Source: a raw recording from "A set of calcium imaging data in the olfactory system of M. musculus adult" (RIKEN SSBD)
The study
In vivo two-photon GCaMP imaging of the adult mouse olfactory system, from sensory neurons to mitral/tufted cells. The collection compares activity during nasal airflow (natural breathing, artificial sniffing or continuous flow) and during odors at several dilutions.

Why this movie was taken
It is one of a series of trials with benzaldehyde or valeraldehyde under periodic or continuous airflow. This one is labelled benzaldehyde 1:100, continuous airflow (both inferred from file labels); the odor itself may be pulsed. The record lists this condition more than once. The tissue is olfactory bulb, mitral/tufted cells (dendrites in glomeruli, inferred); GCaMP variant not recorded. Both panels show the same 509 x 24 µm strip, 0.66 µm per pixel. Top: gray fluorescence, lightly smoothed. Bottom: dF/F against the mean of 47-52 s, 4 µm blur: black no change, red +30%, yellow +80%, white +150% or more, blue -25%, cyan -50%. There are 207 frames, 0.106 s apart, each the mean of 3 scans, covering 47.0-68.8 s of a 76 s recording. Stimulus times are not recorded; onset near 54 s is inferred from other sampled trials' signals. No motion or bleaching correction; the narrow strip limits what can be followed.

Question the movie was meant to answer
Does fluorescence in this strip change around the odor period under continuous airflow and, if so, where, when and in which direction?

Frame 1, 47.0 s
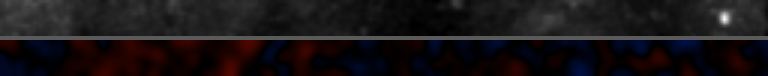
The strip crosses the mouse olfactory bulb, probably through glomeruli, where mitral and tufted cells spread their dendritic tufts and receive glutamate from sensory axons that share one odorant receptor. From other work, periglomerular and short-axon cells inhibit these tufts, while granule cells inhibit the lateral dendrites, so an odor can raise calcium in some output neurons and lower it in others. GCaMP reports calcium entering through voltage-gated channels and NMDA receptors, lagging and smoothing the spikes. Sensory neurons also respond to airflow itself; continuous flow should remove most sniff-like pacing, so the experiment asks what benzaldehyde does to this output layer without it.

The network is now in its pre-odor state. The neuropil glows dimly and unevenly, with brighter patches toward both ends and a darker stretch between, probably reflecting differences in labelled dendrite density and resting calcium. Small, patchy departures from baseline go both ways; a weakly raised stretch in one half could be spontaneous activity, but one frame cannot separate that from noise or slow drift. A compact spot several micrometres across is far brighter than its surroundings yet close to its own baseline, so its brightness is not evidence of firing. It may be a small soma, a thick dendrite in cross-section or autofluorescent material.

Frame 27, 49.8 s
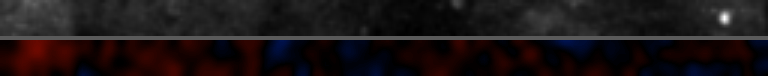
The pre-odor output network shows brief fluctuations in one domain but no sustained change. At one end of the strip, the brighter neuropil rises together by only about 10% at 47.4, 48.4 and 49.8 s, and dips by about as much near 48.1 s. Its neighbour across a sharp edge stays mostly near baseline at the first two peaks. Probably this is part of one glomerulus, where tufts of sister mitral/tufted cells share sensory input and are coupled electrically and by glutamate, so they depolarize together. Spontaneous bursts or residual airflow- or breathing-linked drive could do this; the peaks are about 1 to 1.4 s apart, with no stable rhythm. The bright spot stays in place, arguing against large sideways motion, and its steady brightness gives no sign of axial motion.

The weakly raised stretch noted at 47.0 s vanished by 47.4 s, so it was not slow drift. A faint rise there at 49.8 s ends near the same boundary, hinting at a second shared domain, but is barely above noise.

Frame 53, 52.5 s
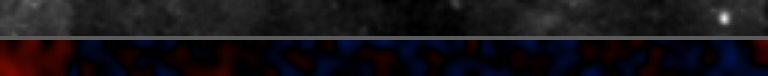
The output network is still in its pre-odor state, and the same end domain keeps fluctuating without a sustained response. Its calcium signal falls from the 49.8 s peak to near baseline by 50.7 s and about 8% below it at 51.1-51.3 s, recovers slightly at 51.6 s, dips again by about 6% to 52.1 s, and is up about 8% at 52.5 s. These dips need not mean inhibition: the baseline averages 47-52 s, peaks included, so quiet moments between bursts read as negative.

The 52.5 s rise stops at the sharp edge again, strengthening the idea of tufts sharing one glomerulus's input. Part of the neighbouring neuropil rises faintly at 50.7 s, when the end domain is near baseline, so the two may be driven separately, though this is close to noise. The rest only flickers, which argues against a strip-wide brightness artifact. The rises come at uneven intervals of about 1 s or more, so nothing here shows a regular airflow- or breathing-paced rhythm.

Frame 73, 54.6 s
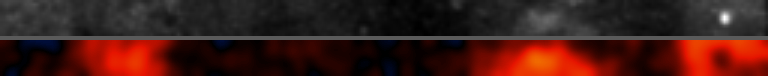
The output network has begun a strong, spatially selective response, probably to benzaldehyde reaching the epithelium. Everything is flat at 54.5 s; one frame later, calcium has jumped in three separate neuropil domains: one just across the sharp edge from the fluctuating end domain, one well beyond the dark stretch, and one around the bright spot at the far end. The rises average about 30-40% and reach about 50% locally, far above the roughly 10% earlier flicker. Two domains measure about 60-85 µm along the strip, close to the typical diameter of an adult mouse glomerulus, about 78 µm [PMC12686850], so they plausibly cut through glomeruli whose receptors bind this odor. Sensory glutamate would then depolarize their tufts almost together; any order is hidden within this 0.1 s step.

The end domain dips about 10% at 53.5-53.6 s and rises about as much at 54.1 s, then is near baseline at 54.6 s, supporting separate inputs and arguing against a strip-wide artifact. Those swings probably belong to its ongoing fluctuations. The bright spot changes much less than its surroundings, favouring autofluorescent material, though high resting fluorescence could also mask a rise.

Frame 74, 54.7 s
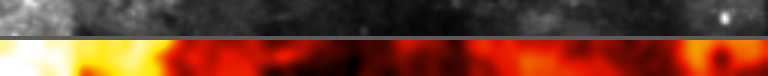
The end domain now joins the response and at once becomes its strongest part. Its tufts go from near baseline to roughly +150% or more within one 0.1 s step, so its quiet at 54.6 s was a longer latency, not insensitivity to the odor. It probably receives its own sensory input, perhaps from a receptor recruited slightly later as odor builds up, or released from early inhibition. In other work, odor onset times in juxtaglomerular cells differ by up to about 150 ms between glomeruli but by only tens of milliseconds within one [PMC6397951], which fits a one-frame delay. The near-simultaneous rise across its roughly 50 µm suggests sister tufts depolarizing together; mutual glutamate excitation and GCaMP's nonlinearity could both steepen it.

The neighbour climbs to about +95%, yet the sharp edge between them holds, so two distinct domains are active. The domain beyond the dark stretch stays near its earlier level, while the one around the bright spot climbs from about +33% to nearly +50%. Weaker signal, roughly 20-30%, spreads into adjoining neuropil, either real dendritic activity or out-of-focus light, while part of the dark stretch stays near baseline. The edge and spot keep their places, which argues against sideways motion.

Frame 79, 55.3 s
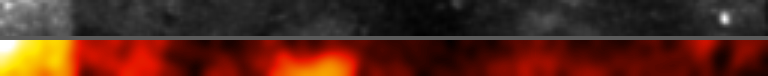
The output network is now responding in sequence, with a late domain rising as the earliest ones fade. Beside the dark stretch, neuropil that was mostly near baseline at 54.7 s climbs over about 0.3 s to roughly +80-100% near 55.0 s, then falls to about +50-60%. It is about 55 µm wide and ends in a dome cut off by the strip's edge, probably one side of another glomerulus. Its delay may reflect weaker or slower receptor drive, or early inhibition by periglomerular and short-axon cells.

The first responders were brief: the end domain's neighbour drops from about +80% to +30%, and the far domains to about +15-25%. The end domain stays at or above +150% until about 55.0 s, then falls to around +80%. Declines this fast suggest a short burst of firing followed by calcium clearance; inhibition, receptor adaptation or residual breathing-linked drive could each end it. Opposite changes in different domains argue against a strip-wide artifact.

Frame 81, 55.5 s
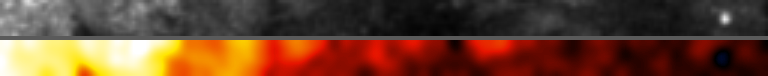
The output network fires a second burst, with activity now concentrated toward one end of the strip. The end domain's neighbour, faded to about +25-30% at 55.3 s, climbs past +80% one step later and to about +125% at 55.5 s, stronger than its first peak. The end domain first falls to around +45%, then rebounds to about +120%. The neighbour thus leads again, as at 54.6-54.7 s, suggesting a stable latency difference between their inputs. The two bursts peak about 0.7 s apart. Before odor this strip had no such rhythm, so a second odor pulse is a likely cause; breathing-linked drive or network rebound remain possible.

A third stretch about 60 µm wide had risen to about +35% with the first burst and fallen to about +10%; it now reaches about +60%, probably another glomerulus recruited more strongly as odor drive builds. The late domain beside the dark stretch fades to about +25%, and the far domains do not rejoin. The end domain's fall is sharp but fits the quick clearance of a brief GCaMP transient, and the edge beside it does not move, so motion is not needed to explain it.

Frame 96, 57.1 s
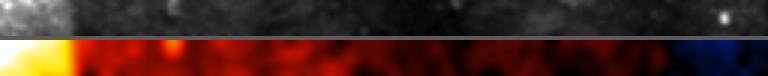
The output network now bursts repeatedly, its domains firing out of step. The end domain's neighbour peaks near 55.5, 56.05 and 56.65 s at about +120%, falling to about +20-30% between. The end domain follows each time by about 0.1 s and is still high at 57.1 s. The bursts are spaced close to 0.6 s, the period of this series' artificial sniffs, and in a repeat trial of this condition they fall at the same moments to within about 0.02 s. Free breathing or network rhythm would hardly repeat so exactly, so odor arriving in timed pulses is the likelier pacemaker, though no valve trace was recorded. In other work mitral and tufted cells follow odor pulses of this speed and faster [PMC9145232]. The third stretch follows the neighbour and grows, from about +60% to nearly +90%. The late domain rises again at 56.3 s, between the neighbour's bursts, consistent with separate inputs.

A compact structure about 10 µm across stays raised between bursts, perhaps a juxtaglomerular soma or thick dendrite with slower calcium clearance.

Around the bright spot, neuropil that responded first does not burst again; it slips below baseline from 56.0 s, to about -4% by 57.1 s. Adaptation or suppression of its sensory input, lateral inhibition, or axial drift could each do this.

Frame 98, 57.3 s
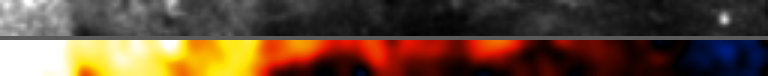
The output network starts another burst in the same order as before. The end domain's neighbour rises from about +20% at 57.1 s to about +70% at 57.2 s, while the end domain drops to the same level. One step later the end domain is at about +150% and the neighbour has reached about +110%. The neighbour's lead has now repeated in every burst, which favours a stable difference in sensory latency or local inhibition. The roughly 0.6 s since its last peak keeps the clock-like spacing, as pulsed odor would. The third stretch climbs alongside it to about +75%.

A patch about 35 µm wide just beyond the dark stretch rises from near baseline to about +35-50%, as it has in each burst so far, perhaps part of another glomerulus. It brightens along one side of the strip, but the bright spot neither shifts nor flickers in time with the bursts, so brief tissue motion is an unlikely cause. The late domain does not take part in this moment; it stays near +10%.

Neuropil around the bright spot stays about 4% low on average, too little to separate suppression from slow drift.

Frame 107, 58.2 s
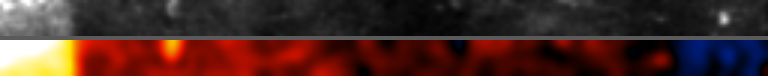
The output network completes one burst and fires another in the same order, so the alternation now looks like a stable cycle. The end domain's neighbour is near +100% at 57.3-57.4 s, falls to about +25% at 57.6 s, peaks again above +110% at 57.9 s and drops to about +20% at 58.2 s. The end domain outlasts each burst, then dips to about +80% as its neighbour rises again. Spacing stays within a few hundredths of a second of 0.6 s, which fits timed odor pulses better than breathing or irregular network activity.

The patch beyond the dark stretch joins both bursts at about +50%, falling to about +10-15% between them. It probably belongs to another weakly driven glomerulus. Fine oblique processes brighten with it, but the bright spot keeps its position and brightness through each cycle, so dendritic calcium explains this better than motion.

The late domain again peaks between bursts, near 57.5 s, supporting a separate phase. The compact structure stays at about +55-65% in both troughs, and the third stretch reaches about +95%. Neuropil around the bright spot sinks slightly, to about 5% low, without following the bursts. Beside it, a small structure absent before odor starts to appear, a sign of slow axial drift.

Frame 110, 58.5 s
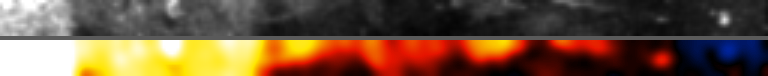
The output network fires another burst in the established order. The end domain's neighbour climbs from about +20% at 58.2 s to +100% at 58.4 s while the end domain is only leaving its dip at about +80-110%. The end domain then returns to +150% or more within one step. The neuropil beyond the compact structure rises slightly later than the part nearer the end domain, so these may be separate glomeruli. It now reaches about +100%, against about +35% in the first burst, while the neighbour's peaks have hardly changed. In other work, glutamate input to some glomeruli facilitates over successive odor samples [PMC8059884], and this stretch may be one of them. The interval of about 0.6 s again fits pulsed odor.

At 58.5 s, the patch beyond the dark stretch averages nearly +60%, only slightly above its earlier peaks, and part of the dark stretch reaches +20-30%. Both have risen with every burst, so this is the usual extent of the response, not new recruitment. Oblique processes brighten along the same side, but out-of-focus light could contribute where resting fluorescence is low.

Neuropil around the bright spot stays about 5% low, so the spread is not strip-wide.

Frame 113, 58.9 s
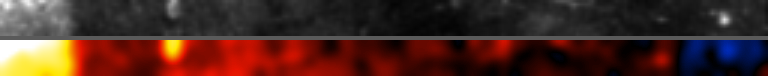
The output network is shutting down the burst, and the domains recover at different speeds. The end domain's neighbour falls from about +110% at 58.5 s to +35% at 58.7 s and +16% one step later, while the end domain stays at about +150% until 58.7 s, then slips to about +110%. Its tufts start later, and probably receive longer drive or weaker feedback inhibition. The compact structure still holds about +80%, fitting slower calcium clearance in a thicker compartment.

The patch beyond the dark stretch drops from about +57% to +15%, and the dark stretch also falls, as both have after each burst. The oblique processes dim too, so they share the burst's timing.

The late domain instead climbs from about +15-20% to +30%, locally +40%, at 58.7 s, then fades. This again places it between the neighbour's bursts, supporting separately timed input. Neuropil around the bright spot remains about 5% low.

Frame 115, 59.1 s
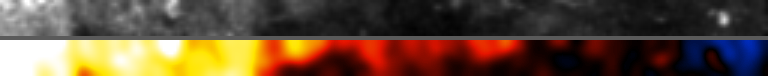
The output network fires its next burst in the established order, about as strong as those before it. The end domain's neighbour starts at about +16% at 58.9 s and reaches +50% one step later while the end domain slips to around +70%. By 59.1 s the neighbour is at about +115% and most of the end domain is near +150%. The interval is again about 0.6 s, so pulsed odor still fits, and the response shows no steady decline.

The third stretch climbs with the neighbour to about +90%, with little of the lag seen at 58.5 s, so that delay is weak evidence for separate glomeruli. Its sharp outer edge still suggests a real input boundary. The compact structure also surges, so it follows bursts rather than simply staying raised.

Beyond that edge, a dome on one side of the strip averages nearly +70%. It has brightened with the neighbour in every burst, whereas the late domain, on the opposite side, is near +10% at this moment. The two are therefore separate pieces of neuropil with different timing, not one domain changing phase. The patch beyond the dark stretch has only begun to rise, to about +30%. Neuropil around the bright spot stays about 6% low.

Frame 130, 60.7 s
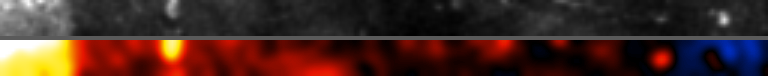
The output network completes this burst and fires two more in the established order, without fatigue. The end domain's neighbour peaks at about +115% near 59.1 s, +123% at 59.7 s and +115% at 60.3 s, falling to about +15-25% between and at 60.7 s, while the end domain dips to about +75% before each return. Spacing stays at 0.6 s, as timed odor pulses would give. The third stretch now peaks at about +105-115%, matching the neighbour.

The patch beyond the dark stretch peaks with each burst at about +50-60% and is near +10% between, slightly after the neighbour and just before the end domain. Oblique processes brighten at the same moments. The bright spot's position and brightness show no matching cycle, so motion contributes little to these swings.

A small structure about 40 µm from the bright spot holds at about +20% with noise, ignoring the bursts. It was not visible before odor, and the bright spot has crept about 1 µm from its starting place, so slow tissue drift has probably brought it into focus. In a repeat trial where it is visible from the start, it dims instead. Neighbouring neuropil stays 5-7% low.

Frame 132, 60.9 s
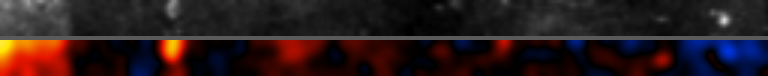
The output network falls into its deepest trough since the response began, and the next burst fails to start. The end domain drops from about +110% to +35% within 0.2 s, while its neighbour sinks from about +17% to baseline. In earlier cycles the neighbour was already climbing again by this time, about 0.55 s after its last peak; now both decline together. If odor pulses have been pacing the bursts, the pulses have probably stopped. In a repeat trial the bursts stop at the same moment, which favours the end of odor delivery over receptor adaptation or one long breath.

The compact structure falls only from about +100% to +63%, again consistent with slower calcium clearance. The late domain fades to about +5%, while the dome opposite it still holds nearly +20%.

The small structure near the bright spot slips from about +23% to +14%, within its usual noise. Neuropil around the bright spot stays about 7% low, so whatever lowers it outlasts the burst.

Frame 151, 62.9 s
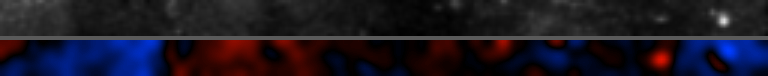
The odor response has ended, and its strongest domains now sit below their resting level. The end domain loses its remaining calcium by 61.2 s and reads about -12 to -15% by 61.8 s. No burst follows for two seconds, although ten had come at near-clockwork intervals, so pulsed odor that has stopped explains both the rhythm and its end.

The neighbour also stays about 10% low. It was mostly flat before odor, so this dip is more convincing than the end domain's, and it recurs in a repeat trial. Lingering inhibition or lost sensory input could cause it; in other work, suppressed calcium in mitral/tufted tufts usually accompanies a drop in glutamate input [PMC8059884]. The third stretch reaches baseline, then drifts up to about +6-9% across the boundary, arguing against strip-wide bleaching. The compact structure decays to about +20% by 61.5 s, at roughly half the speed of the neuropil. The dome opposite the late domain flickers up once more, from about +10% to +24% at 61.0 s, when an eleventh burst would have been due, and fades slowly.

The patch beyond the dark stretch also stops swinging. Near the bright spot, the low neuropil (about -8%) and raised small structure (about +18%) outlast the response; drift explains the small structure, and may or may not explain the neuropil.

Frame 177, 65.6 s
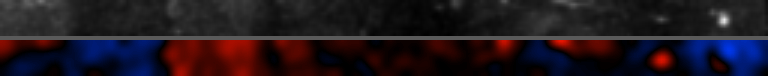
The output network stays quiet after the odor, with no odor-like burst for another 2.7 s, but it has not returned to its earlier resting pattern. The end domain's neighbour creeps up from about 11% to 7% below baseline, while the third stretch just across its boundary edges up unevenly from about +8% to +13%, touching +19% at 65.1 s. Opposite offsets across that edge appear in a repeat trial too, so they are unlikely to be chance drift; they could reflect lingering inhibition or reduced input beside weak continued input. The bursting calcium transients cleared within about half a second, so slow GCaMP decay is unlikely.

The end domain shows hints of its pre-odor fluctuations: part of its tuft rises by about 5-10% at 64.1 and 65.0 s and is up slightly at 65.6 s, and it sinks about 10% low around 63.3, 64.7 and 65.2 s. Spontaneous or airflow-linked drive may be returning, but the rises favour one side and are close to noise.

Near the bright spot, low neuropil and the raised small structure hold their levels. The spot also stays at its shifted place, so the tissue has not moved back.

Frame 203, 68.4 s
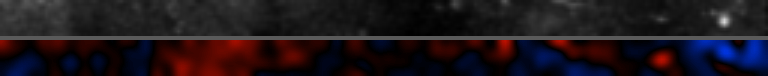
The output network stays free of odor-like bursts, while the end domain's spontaneous fluctuations return more convincingly. About half its tuft averages +12% at 66.6 s, nearing +40% at one corner, and is up again at 67.0-67.1 s, then the domain sinks about 5-10% below baseline at 67.4 and 68.0 s with a small rise between. The rises stop at the same sharp edge and resemble the pre-odor events in average size, though they favour one side. Resting sensory or airflow-linked drive has probably resumed, without recruiting the neighbour as odor did.

The neighbour itself climbs unevenly from about 7% low to baseline by 67.8-68.4 s, as fading inhibition or recovering tonic input might do. The third stretch keeps about +10-13%, so one shared axial shift explains their opposite offsets poorly. Its slow elevation could be continued weak input or local drift.

Near the bright spot, the low neuropil and raised small structure barely change.

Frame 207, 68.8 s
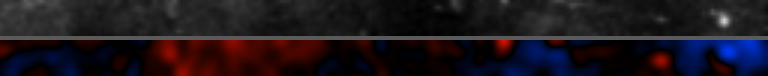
The output network stays quiet, and nothing here exceeds its resting fluctuations. The end domain dips about 7% below baseline by 68.7 s, then returns close to baseline a step later, within its pre-odor range. Its neighbour stays near baseline, so its post-odor dip has worn off, as fading inhibition or recovering tonic input would allow.

Recovery is incomplete elsewhere. The third stretch holds about +10%, more than 8 s after the last strong burst. That is too long for GCaMP decay alone, leaving weak continued input or local drift. Near the bright spot, the neuropil remains about 8% low and the small structure raised; drift accounts for the structure, while the neuropil could also have lost some resting input.

Over the recording, the strip answered the question mainly with excitation: selected domains burst ten times from about 54.6 to 60.3 s, in a stable order, under nominally continuous airflow. The exact 0.6 s spacing and its repeat in a second trial point to pulsed odor rather than breathing, though neither was measured here, and odor-evoked inhibition remains unproven.

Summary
Mitral and tufted cells probably spread their tufts through glomeruli here, so neuropil sharing one receptor's input fluctuates together, while local inhibitory cells shape its timing. Before odor, only the end domain fluctuated clearly, by about 10% and without a regular rhythm. Between 54.5 and 54.6 s, three separate domains brightened within one frame, probably as benzaldehyde drove their sensory axons. The end domain joined one step later at about +150%, and a late domain beside the dark stretch peaked near 55.0 s. The two far domains then faded for good. From 54.7 to 60.3 s, the end domain and its neighbour burst ten times, about every 0.6 s, always with the neighbour leading by about 0.1 s. The third stretch grew from about +35% to +115% over these bursts, a patch beyond the dark stretch joined every one, and the late domain rose between them. No burst followed at 60.9 s, and the end domain fell slightly below baseline by 61.8 s. Its resting fluctuations returned by 66.6 s and its neighbour reached baseline by about 68 s, but the third stretch stayed about 10% raised to 68.8 s.

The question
Fluorescence in this strip clearly changes around the inferred odor period, mainly upward. The frames at 54.6-54.7 s show onset, 55.3 s the staggered domains, 58.2 s sustained activity in the end domain, and 60.9 s the collapse. The strongest rises lie in the end domain (+150% or more), its neighbour and the third stretch (each above +110%); those in the far domains are weaker and briefer. Neuropil around the bright spot is among the first to rise, then slips below baseline from 56.0 s, reaching about -8%, which slow drift or lost sensory input could explain. So the movie answers where, when and in which direction clearly for excitation. A second trial of the same condition repeats the pattern almost frame for frame, which makes chance or spontaneous bursting very unlikely. Valve times, breathing and a blank-odor control are missing, so odor causation is strongly supported but not proven, and inhibition remains open.

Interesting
1. Bursts recur every 0.6 s under nominally continuous airflow, with about 0.01 s of jitter after the first interval, at the same times in a repeat trial, and with no such rhythm before odor. Odor delivered in pulses is the likeliest pacemaker; breathing and network rhythm fit poorly, and the bright spot shows no burst-locked motion. Confidence in the repetition is high; in the odor pulses, moderate to high. Recording the valve, odor concentration and respiration would settle it.

2. Domains keep different times and histories under the same stimulus: the neighbour leads, the end domain outlasts it, the late domain fires between bursts, the third stretch grows, and the far domains quit after the first burst. Facilitating and adapting glutamate inputs are known from other work [PMC8059884], so different receptors could set much of this; local inhibition could add to it. Confidence in the order and growth is high; in the mechanism, low. Varying concentration, imaging sensory axons separately and blocking GABA receptors locally would test it.

3. After the bursts, the neighbour dips about 10% and recovers by about 68 s, while the third stretch beside it stays about 10% raised. A repeat trial shows both offsets, so chance drift is a poor explanation; lingering inhibition or lost input beside weak continued input could cause them. Confidence is moderate that they follow the odor period and low for the cause. Blank-air controls and volumetric imaging would test it.

